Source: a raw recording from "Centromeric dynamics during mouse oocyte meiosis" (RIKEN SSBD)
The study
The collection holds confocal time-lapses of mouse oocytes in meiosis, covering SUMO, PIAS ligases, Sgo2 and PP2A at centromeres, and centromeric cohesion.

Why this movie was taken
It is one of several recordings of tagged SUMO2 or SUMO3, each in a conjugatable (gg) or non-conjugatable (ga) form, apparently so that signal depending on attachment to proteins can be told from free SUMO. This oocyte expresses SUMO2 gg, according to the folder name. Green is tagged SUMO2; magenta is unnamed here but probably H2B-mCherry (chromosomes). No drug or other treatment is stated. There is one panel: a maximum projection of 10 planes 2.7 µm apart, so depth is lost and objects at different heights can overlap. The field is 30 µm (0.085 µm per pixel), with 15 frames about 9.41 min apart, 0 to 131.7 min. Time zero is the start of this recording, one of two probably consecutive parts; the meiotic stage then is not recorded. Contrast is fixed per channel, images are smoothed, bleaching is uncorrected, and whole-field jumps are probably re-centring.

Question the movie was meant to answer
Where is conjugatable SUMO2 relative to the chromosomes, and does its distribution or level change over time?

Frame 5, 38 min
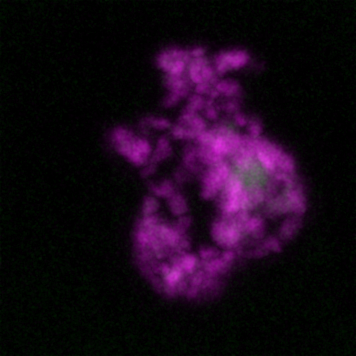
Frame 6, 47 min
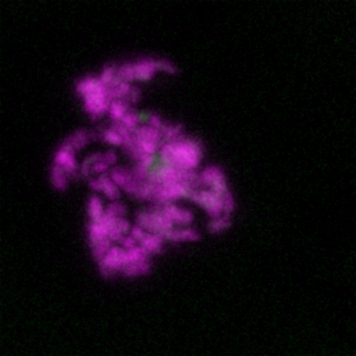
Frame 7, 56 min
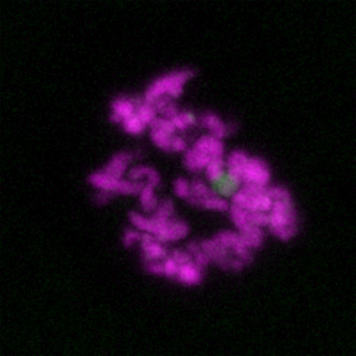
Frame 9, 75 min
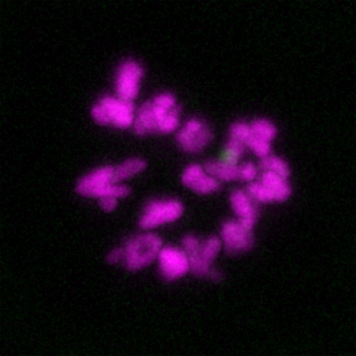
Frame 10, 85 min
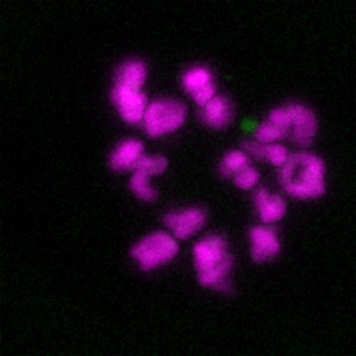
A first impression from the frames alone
A diffuse SUMO2 patch rounds up into a compact body after breakdown, then is lost about an hour later. Frames: at 38 min the strongest SUMO2 is a broad patch in a curved chromatin lobe. By 56 min it is a brighter, rounded body about 2 µm across. It dims by 66 min, holds until 85 min, halves by 94 min and is undetectable from 103 min. A smaller spot is present at 47-56 min and then lost. Rounding up in open cytoplasm looks like coalescence of a condensate, not passive dilution. Inference: a SUMO-rich nucleolar remnant is the most likely identity, because the patch arises where the nucleolar shell probably was.

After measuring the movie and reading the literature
Shrinking SUMO2 body, perhaps the dissolving egg nucleolus
In three of three mouse egg cells filmed while the nucleus broke down, one round SUMO2-bright body was left among the chromosomes and became smaller and weaker over the next one to two hours; it is probably, but not provably, the last of the nucleolus.

What cannot be tested comes first. There is no nucleolar marker, no raw z-stack, no non-conjugatable SUMO recording through nuclear breakdown, and no frame between the key stages. Identity and mechanism are inferred.

The first reader saw a broad SUMO2 patch become a compact body that vanished about an hour later, and read it as a condensate rounding up, probably nucleolar. The patch, body and loss are real. In L18 the width falls from 3.1 to 1.0 µm and the projected signal from about 99,000 to 4,700 units, decreasing at every step. The brightening at 56 min is real in the projection, yet projected signal falls at the same time. This favours loss over gathering. The same shrinking body occurs in 3 of 3 SUMO2gg oocytes filmed through breakdown, with losses of 21-, 8- and 114-fold. The losses are not smooth everywhere: in L19 the signal rises once, from 27k to 29k.

In 2 of 3 oocytes an earlier stage is caught. As nucleoplasmic SUMO2 disappears, the inside of the chromatin-rimmed nucleolus stays filled, as a disc of 9-10.5 µm. One frame later there is a 2.4-2.6 µm body, free of H2B once clear of chromosomes. The simplest reading, about 65%, is that this is the last of the dissolving nucleolus. Against it, L18 itself never shows the disc alone; nucleolar interiors are not brighter than nucleoplasm before breakdown; brightness rises between disc and body, so some compaction may occur; and L21 has no identifiable round body at frame 6 and a black frame 8. Residue of the bright SUMO bodies seen before breakdown is the main rival.

Maximum projection of planes 2.7 µm apart can distort peak values and hide a small body; the SUMO3gg body drops out for one frame and returns. It does not readily produce decreasing width in 3 of 3. Chromatin SUMO2 also fades, 2.7-fold in L18, so part of the loss may be general. After 94 min departure from the imaged volume cannot be excluded.

A late body is present in 2 of 2 conjugatable post-breakdown recordings, one probably of the same L19 oocyte, and 0 of 1 non-conjugatable. Stage and contrast are unmatched, so a need for conjugation is only a hint.

The paper was not found. Nearest in print, SUMO2/3 dots inside the nucleolus of growing oocytes and SUMO on the perinucleolar rim (PMC9194678), and a karyosphere recognisable for a time after breakdown (PMC11503394). What is left as new is the live time course of one tagged-SUMO2 body: a modest new case of known nucleolar dissolution.

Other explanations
A) Coalescence of dispersed SUMO2 with conserved content (first reader's mechanism): about 0.1. For: peak rises in L18 frames 6-7, in L19 frames 7-9, and from disc to body in L19 and L21. Against: over the first two measured intervals projected integral falls 67% in L18 and 45% (first interval) in L19, and 69% between L21 frames 5 and 7. A 3D integral, the proper test, cannot be made.
B) Residue of the bright non-nucleolar SUMO bodies or chromocentre foci of the GV: about 0.22. For: these are the brightest structures before breakdown, some sit on the NLB rim, spots cluster near the disc edge in L19 frame 6, and L18 shows no isolated disc. Against: L21 frame 5 has a round body separate from the irregular chromatin foci. The small L18 spot may be this type.
C) Aggregate of over-expressed tagged SUMO: about 0.1, overlapping with the others. For: exogenous tag, no endogenous stain here. Against, weakly: no body in 1 of 1 ga oocyte (score 4-9, frames 1-39, versus 34-54 in SUMO2gg_1_L19 frames 1-5 and 23-35 in SUMO3gg_1_L13 frames 1-3 and 5). Stage and contrast are not matched.
D) Bleaching or depth: can contribute. Chromatin green also fades (2.7-fold in L18). The SUMO3gg body is missing at frame 4 (score 6.5) and back at frame 5, so plane sampling can hide a small body. Neither predicts a steadily decreasing width in 3 of 3.

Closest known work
Nearest, PMC9194678 (opened in passages): endogenous SUMO2/3 in mouse oocytes lies in the nucleoplasm, on pericentromeric heterochromatin and as dots inside the nucleolus of maturing (growing) oocytes; in SN oocytes it is enriched on the heterochromatin rim. Same: SUMO in and around the oocyte nucleolus. Different: fixed cells; the passages read do not follow SUMO in the nucleolus through breakdown.
PMC11503394 (opened in passages): review; the karyosphere disintegrates gradually and remains structurally recognizable for some time in the mouse. Different: no SUMO in the passages returned.
PMC4016838 (opened in passages): Hoechst time-lapse; chromatin condenses into the former nucleolus position within about 8 min around breakdown. Different: no SUMO, no remnant followed.
PMC4921027 and PMC8082495, opened in passages: NLB composition and fibrillarin-GFP; no SUMO time course in what was returned.
PMC4616058 (abstract only): SENP3 on oocyte spindles.
Left as new: only the live time course of a tagged-SUMO2 body after breakdown, 3 of 3 oocytes.

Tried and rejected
Rounding at constant content: not supported by projected integrals. Saturation: none in green after frame 3. My earlier wording that peak brightness, hence concentration, stays roughly constant is withdrawn as a mechanism test: the coefficient of variation is 0.21-0.27 with the last frame left out, planes are 2.7 µm apart, and late bodies approach the size at which peak depends on blur. Half-diameters in a check were not used for the large discs (background ring inside the disc). Threshold area for L18 frame 4 is meaningless (whole nucleus). SUMO3ga was not opened (limit of five); no listed ga movie is of the breakdown series.

